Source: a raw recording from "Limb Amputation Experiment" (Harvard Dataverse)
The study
The authors image the ventral nerve cord of living adult flies repeatedly through an implanted dorsal thoracic window. This collection follows ten adult females, five intact controls and five with the left front leg amputated, from day 1 to day 15 after implantation.

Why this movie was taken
It is one amputated fly (Act88F-Rpr/+; iav-Gal4/UAS-GFP). White is GFP in axons of chordotonal (proprioceptive) sensory neurons in the front-leg (T1) region; it shows structure, not activity. The left front leg was cut at the thorax-coxa joint after frame 1, on about day 2 (exact time unknown). Frame N is day N. Frames 2, 3 and 12 are black (no data), so the first image after the cut is frame 4, 2.9 days after frame 1; the last is at 13.9 days. Each frame is a standard-deviation projection of 101 two-photon planes, 1 µm apart, taken under CO2 and aligned. Inferred orientation: anterior up, fly's left on image left. Field 272 x 181 µm. Contrast and detector gain are fixed, with no bleach correction. Daily remounting, optical access and photobleaching can alter brightness or apparent shape, even on one side.

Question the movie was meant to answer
Does the GFP signal of front-leg chordotonal axons change over two weeks after left front leg removal, and if so, where and when?

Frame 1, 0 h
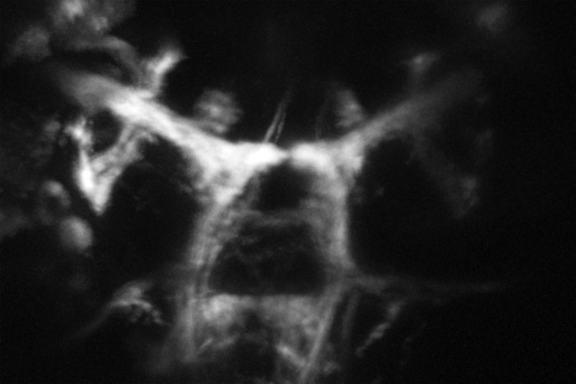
The front-leg chordotonal neurons are stretch and vibration sensors whose cell bodies sit out in the leg, the largest group in the femur. Each sends an axon through the leg nerve into the T1 neuromere, where its terminals report joint position, movement and vibration to motor and ascending circuits. Because the soma supplies the axon with survival factors such as NMNAT, cutting the leg at the thorax-coxa joint should strand the central axons. In other fly nerves, severed axons then undergo Sarm-dependent Wallerian degeneration, usually fragmenting within days before glia clear the debris.

Here, before the cut, both sides are connected: a continuous GFP-filled bundle enters from each side, probably the leg-nerve projection, and broadens into dense arbors that nearly meet at the midline. Tracts continue posteriorly toward a second labelled zone, and thin fibres run anteriorly, probably toward the neck. Some of these could belong to other legs or to wing or haltere chordotonal organs, so they may survive the cut.

The left entry bundle and its lateral V-shaped structure are already brighter than their right counterparts, probably from uneven optical access. Left-side loss must therefore be judged against this baseline, with the uncut right side as an internal control.

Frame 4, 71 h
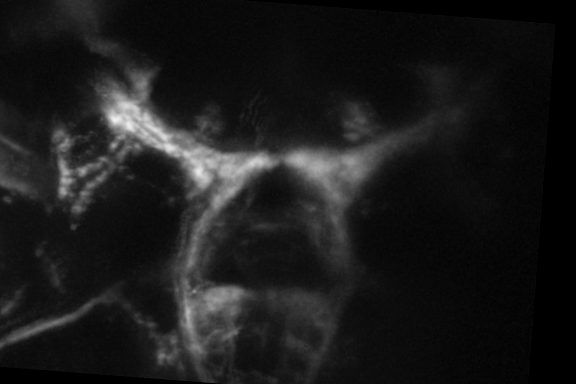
About two days after the cut, whose exact hour is unknown, most severed left axons are still in place, but one of their likely terminal fields is already failing. A rounded GFP cluster lies anterior to each arbor; before the cut the left one was about 1.7 times brighter than the right, and it now carries only about half the right one's signal. General dimming cannot reverse the two sides, so early breakdown of cut terminals is likely, though tilt could contribute to one day's change.

The left leg-nerve bundle still runs unbroken into the T1 arbor and remains brighter than its intact counterpart. Bundle and arbor have dimmed on both sides, which probably reflects optical access or bleaching. The bundle's outer end stops short of its former reach, which tilt could explain.

The left lateral V-shaped structure, nearly continuous before, is now granular and beaded. Its brightness has fallen only in step with the faint right structure, but in two intact control flies it stays solid, so its beading looks more like injury than sharper focus. Swelling and beading precede fragmentation in other severed fly axons, as cytoskeletal breakdown begins. The surviving bundle fits a lag before breakdown, GFP in disconnected remnants, or axons that were never cut.

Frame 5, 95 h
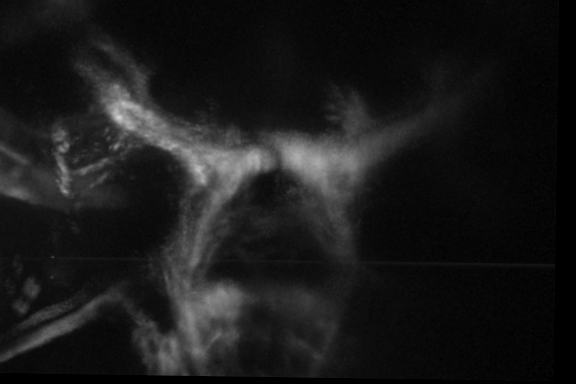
About three days after the cut, degeneration is now visible in one place on the left. The rounded cluster anterior to the left arbor has broken down to a few faint specks, with less than a fifth of the signal of its right partner, which has held. Loss on one side, with fragments left where a terminal field had been, is what Wallerian breakdown of cut axons would produce. It is somewhat slower than in front-leg taste axons, which were no longer visible two days after the leg was cut next to the thorax [PMC5565368].

Elsewhere the balance is shifting too. The severed left leg-nerve bundle has lost more than a third of its GFP since 71 h, and its bright fascicles have merged into a duller, grainier band, while the intact right bundle has barely changed. The left arbor has dimmed and the right has held, so the left's lead over the right before the cut is gone and the two are about equal. The lateral V-shaped structure has thinned to scattered granules, perhaps fragments being engulfed by glia.

Posterior tracts have blurred too, so altered optical access could explain part of the change in bundle and arbor. The left projection remains continuous into T1. The bundle's outer strands are traceable further out again, so their apparent shortening at 71 h was probably tilt, not die-back.

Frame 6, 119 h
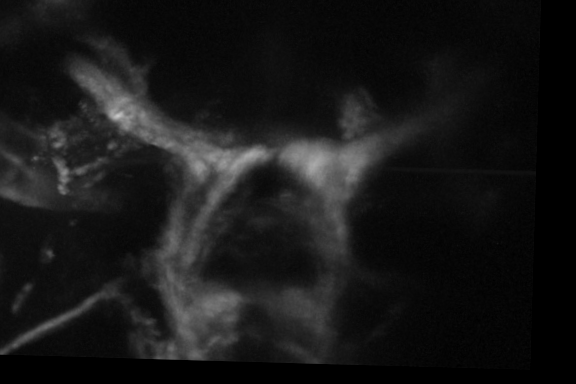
About four days after the cut, the cluster anterior to the left arbor has all but disappeared, with roughly a tenth of the signal of its right partner, which stays plain. This is the second day running that it has faded alone, so tilt is an unlikely cause; cut terminals have probably fragmented and been cleared. By contrast the severed left leg-nerve bundle remains an unbroken band into T1, with its outer part easily traced. Its grain is much as at 95 h. A bundle of many axons can look continuous while some of its members break, so this does not show that all of them are intact.

The lateral V-shaped structure persists as granules with little further loss.

In the left arbor near the midline, diffuse GFP has thinned and a curved tract running posteriorly stands out, while the intact right arbor stays dense. Fine terminals may be losing GFP before the thicker axons, exposing a tract that could include uncut neurons from other segments. The right posterior tract is also clearer, so a different tilt or focus could explain the exposed tract, but the arbor's loss is in line with the loss of the anterior cluster.

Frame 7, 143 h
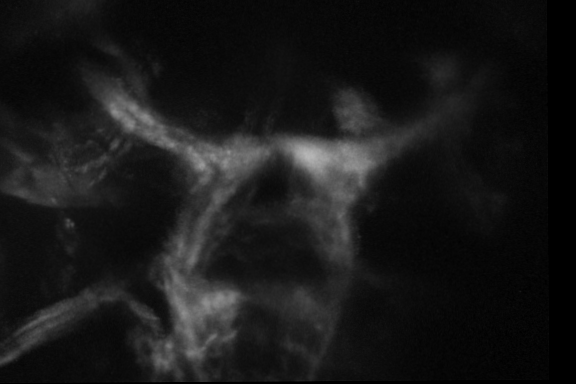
About five days after the cut, the left T1 arbor falls clearly behind the right. The intact right arbor has brightened a little while the severed left one has lost about a fifth of its GFP in a day, leaving it at about 0.6 of the right, compared with 1.3 before the cut. Diffuse GFP again surrounds the left curved tract, so the gaps seen at 119 h depended on focus, but the total signal has still dropped. Terminals of cut axons losing GFP would do this. Optics may add to it, but in the uncut second neuromere the left side remains the brighter one.

The cluster anterior to the left arbor is now essentially absent. Its right partner is brighter than on any day since the cut, and thin anterior fibres close to the missing cluster are in view, so poor access to that region is not the reason.

The severed left leg-nerve bundle is narrower and shows separate strands, yet runs without a gap into T1. The uncut posterior nerve on the same side also resolves into strands, so focal depth could explain the splitting, and the faded outer end has recovered before. The lateral V-shaped structure has lost its brightest granular limb, leaving faint oblique strands. It is dimming while the faint right structure has brightened, which favours loss of injured axons or removal of debris over a general fall in light.

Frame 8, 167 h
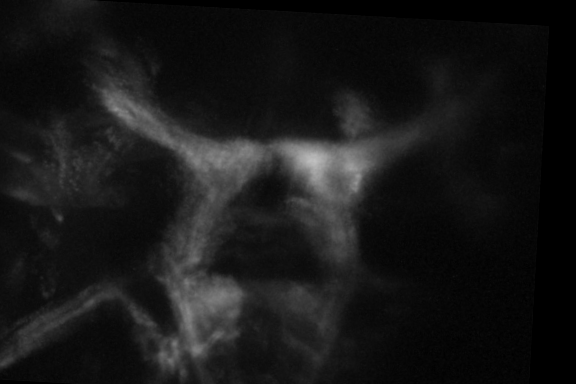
About six days after the cut, the severed left projection still holds GFP along its whole visible course into T1, with no gap or coarse fragmentation. Cut front-leg taste axons were no longer visible after two days [PMC5565368], so clearance of this bundle is slow or some of its labelled axons were never cut, for example those of chordotonal neurons with cell bodies in the thorax. GFP alone cannot tell living axons from undegraded remnants.

The separate strands at 143 h have merged into a smooth band, and the left curved tract has blurred too. That reversal argues against selective axon loss within the bundle and favours a focus change, since parts of the intact right side and the posterior neuromere have also softened. The left arbor stays at about 0.6 of the right. The cluster anterior to it has not returned although its right partner is plain, which makes that absence the most consistent sign of left-sided loss.

The lateral structure is now a loose scatter of granules, with its smoother background fainter. This could be breakdown debris or glial engulfment, but its identity remains uncertain.

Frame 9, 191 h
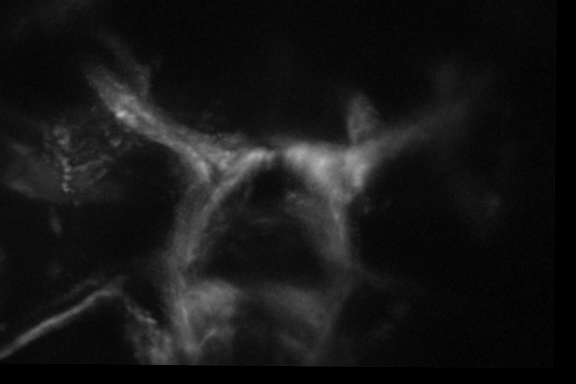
About seven days after the cut, the left leg-nerve axons still carry GFP without a break into T1, but the arbor they feed looks patchier. A dark cleft now separates the bundle's inner strand from the curved tract running posteriorly from the midline, while the intact right arbor remains filled. Fine terminals of severed axons could be thinning, unmasking a tract that includes uncut neurons, with blurrier days hiding the gaps. The left arbor's total GFP has not fallen since 167 h, however, and the uncut left posterior nerve has also narrowed to a crisp strand, so sharper optics are enough to explain the cleft.

The right arbor's brightest part has dimmed, which narrows the left-right difference: the left is now at about 0.7 of the right. That is still only about half its value relative to the right before the cut, so the deficit remains. The cluster anterior to the left arbor is still missing.

The lateral structure again shows a beaded strand and small ring-like profiles, so some of its fading at 143 and 167 h was focus. Even so it holds only about a seventh of its GFP from before the cut, and has not returned to a solid form. The beads could be swollen remnants of axons or debris held in place.

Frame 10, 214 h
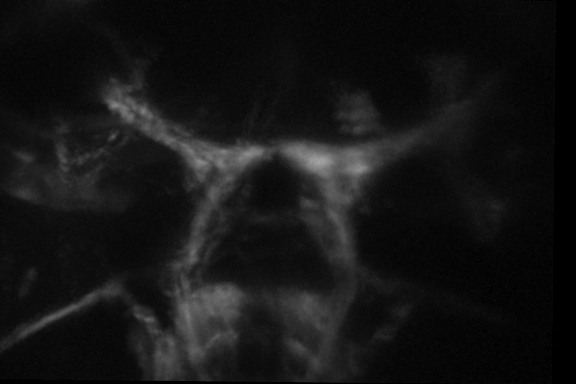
About eight days after the cut, the severed left axons still hold GFP without a break into T1, though the bundle looks slimmer and its outer part grainier. The clearest left-sided change is along the posterior tract. The diffuse GFP that flanked its lateral edge at 191 h has largely gone, leaving a narrow band with fine strands beside it. Severed collaterals could be thinning around a tract that includes uncut axons.

The intact side weakens that reading. The right arbor has also become shallower and dimmer, and its posterior tract has separated from the surrounding haze, so a shared change in tilt or focus probably explains much of this. Both arbors have dimmed together, leaving the left at about 0.7 of the right. The cleft within the left arbor has partly filled in, so it was not progressive terminal loss. The anterior cluster is still missing on the left and plain on the right, with thin fibres sharp beside it.

The lateral structure again shows two beaded limbs of its original V. Beads recurring in the same place suggest remnants that stay put and go in and out of focus. They carry only about a tenth of the GFP from before the cut, while the right structure is relatively well preserved, so most of the left one's signal has gone.

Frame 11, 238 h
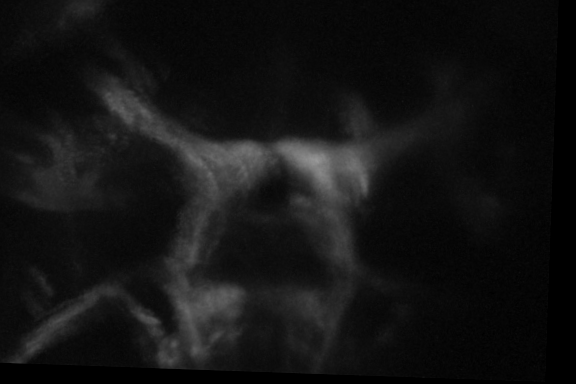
About nine days after the cut, the severed left projection still carries GFP without a break into T1, so most of it has not been cleared. The left arbor beside the midline has blurred into an even haze, while the intact right arbor looks deeper and more filled. The balance between them has hardly moved: the left remains at about 0.7 of the right, so this is not new loss but a deficit that has held since 143 h. A steady deficit fits cut terminals that had already lost their GFP, leaving axons that persist or were never cut.

The optics are poorer today. The right leg-nerve bundle has faded, the uncut left posterior nerve has dimmed and softened, and the right anterior cluster is fainter, though still visible where its left partner is not. Diffuse GFP again flanks the left posterior tract on its lateral side, so its disappearance at 214 h was not collateral loss.

The lateral structure's beaded limbs have dissolved into haze. They have vanished and returned before, so the day's blur says little about glial clearance, but the structure is now down to about a tenth of its starting GFP.

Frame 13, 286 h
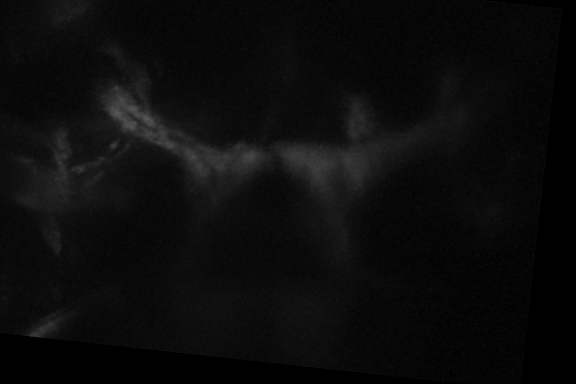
About eleven days after the cut, the severed left leg-nerve axons still carry GFP into the T1 arbor and are now among the brightest structures left. The main loss lies elsewhere, and on both sides: the posterior tracts have nearly vanished, the second labelled neuromere has gone dark, and only a short piece of the uncut left posterior nerve remains. Cutting one front leg should not erase uncut axons while sparing the cut ones, so blocked or tilted optical access to posterior tissue is more likely than degeneration. Bleaching alone would not spare the left bundle so selectively.

Both arbors have lost most of their signal with that change, and the right has lost its bright core, so the two now look closer to equal. This is a poor session for comparing them. The left remains slightly behind, at about 0.85 of the right, and has not regained the lead it had before the cut. Anteriorly, where access is better, the rounded cluster is visible on the right and still missing on the left, so the left-sided deficit is not just a matter of viewing conditions.

Distinct strands reappear in the left bundle, and a beaded strand runs from the lateral structure toward it. Both could be fragmenting axons, but they have come and gone with focus before.

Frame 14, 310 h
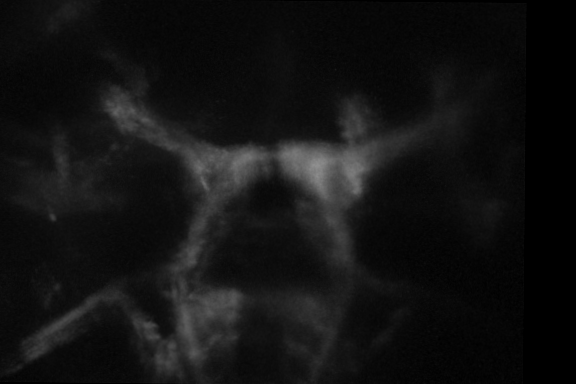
About twelve days after the cut, the uncut posterior axons are visible again: both posterior tracts, the second neuromere and the left posterior nerve have all regained GFP within a day. Degenerated axons could not be rebuilt that fast, so their disappearance at 286 h was lost optical access, as suspected.

With the view restored, the intact right T1 arbor has recovered its bright core and again clearly outshines the left, which is back at about 0.6 of the right, as on days five to nine after the cut. In the uncut second neuromere the imbalance runs the other way, with the left about twice as bright, so a general left-sided dimming cannot explain the T1 deficit. Loss of GFP from severed terminals can, although tilt could affect the two neuromeres differently.

The return of the view is also a test of the missing anterior cluster. Its right partner has brightened again, but nothing reappears on the left. That part of the projection was therefore lost, not hidden.

The left leg-nerve bundle is duller and grainier but still unbroken into T1, so wholesale clearance has not happened. The lateral beaded strand has faded again, as it has before on blurrier days.

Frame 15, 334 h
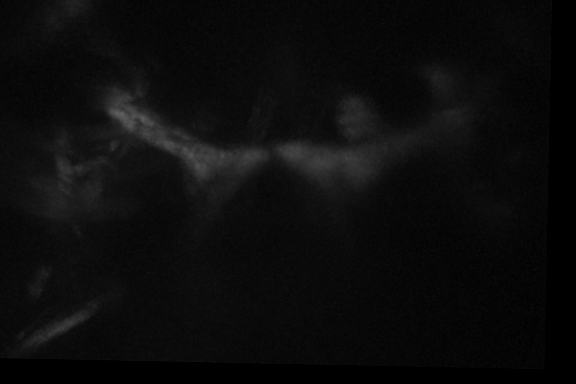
About thirteen days after the cut, the severed left leg-nerve bundle still carries GFP unbroken into T1, with distinct strands, and is again the brightest structure. What has vanished since yesterday is mostly uncut: both posterior tracts and the second neuromere are dark, and the left posterior nerve is reduced to a short piece. This repeats the 286 h pattern, which reversed within a day, so lost optical access is again likelier than degeneration. The right T1 arbor has dimmed with them and the two arbors are close to equal, as at 286 h, so this session cannot measure the arbor deficit seen on better days.

Anterior tissue remains in view, and there the loss is clear. Thin fibres and the right rounded cluster are visible, but the left cluster is absent, as it has been since about 143 h. The lateral structure's beaded V has returned faintly, with under a tenth of its starting GFP, which fits remnants that stay in place.

Over two weeks, this fly therefore shows a sustained left-specific loss confined to parts of the projection: the anterior cluster, most of the lateral structure and, less securely, part of the arbor. The bundle survives. Slow clearance, stable GFP in dead remnants or uncut labelled axons could each explain that.

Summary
Front-leg chordotonal neurons sense joint position, movement and vibration from cell bodies in the leg, and send axons through the leg nerve into T1. Amputation separates those axons from their somata. In other work, front-leg taste axons cut next to the thorax were no longer visible in T1 after two days, and their clearance needed the glial receptor Draper [PMC5565368]. At 0 h, before the cut, GFP filled both leg-nerve bundles and arbors, brighter on the left, with a rounded cluster anterior to each arbor.

The left cluster went first: 1.7 times as bright as the right at 0 h, about half at 71 h, specks at 95 h, and about a tenth or less from 119 h onward. The left lateral V became beaded by 71 h and fell to under a tenth of its starting GFP. The left arbor fell from 1.3 times the right to parity at 95 h and about 0.6-0.7 from 143 to 238 h and at 310 h. The left bundle dimmed and thinned but stayed unbroken into T1 to 334 h. At 286 and 334 h uncut posterior tracts vanished too; their return at 310 h shows that optical access, not degeneration, hid them at 286 h.

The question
Yes, in part of the projection. A left-specific loss began by 71 h, about two days after the cut, and was largely established by 143 h. It is clearest in the anterior cluster, strong in the lateral V, and moderate in the arbor, where the two arbors came close to equal at 286 and 334 h, when access was poor. Overall dimming occurred on both sides and cannot be attributed to amputation.

Other flies support this. In three more amputated flies the left cluster, lateral V and arbor all lost ground to the right: the cluster went from 1.1-2.3 times the right to 0.1-0.25, and the arbor from 1.1-1.8 to 0.5-0.95. In two intact controls the left cluster stayed brighter than the right, the V stayed solid, and the arbor kept its left lead. Bundle brightness does not separate the groups as cleanly. Wholesale loss of the left projection did not occur, and persisting GFP does not show that the axons are alive or functional.

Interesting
1. The anterior left cluster vanishes within days and never returns, although its right partner and thin anterior fibres are visible. It is probably a terminal field of cut axons. Confidence is high that the loss is real and follows amputation, low about which neurons form it. Label chordotonal subtypes separately and repeat the amputation in Sarm and draper mutants.

2. The left bundle outlasts the anterior cluster, and the arbor keeps part of its GFP. Uncut labelled neurons, such as iav-Gal4-positive wing chordotonal neurons, may contribute to the arbor, or debris in the thick bundle may be cleared slowly. Confidence is low. Label leg and thoracic chordotonal neurons separately, add a presynaptic marker, and normalise to a second, uncut-neuron label.

3. The lateral V turns beaded after the cut, with ring-like profiles at 191 h, and its beads recur in place to 334 h. In control flies it stays solid, so the beads are probably remnants of injured axons that drift in and out of focus. Confidence that it is injury-related is moderate; its identity is unknown. Glial and membrane markers, or electron microscopy, would show whether debris is held in glia.

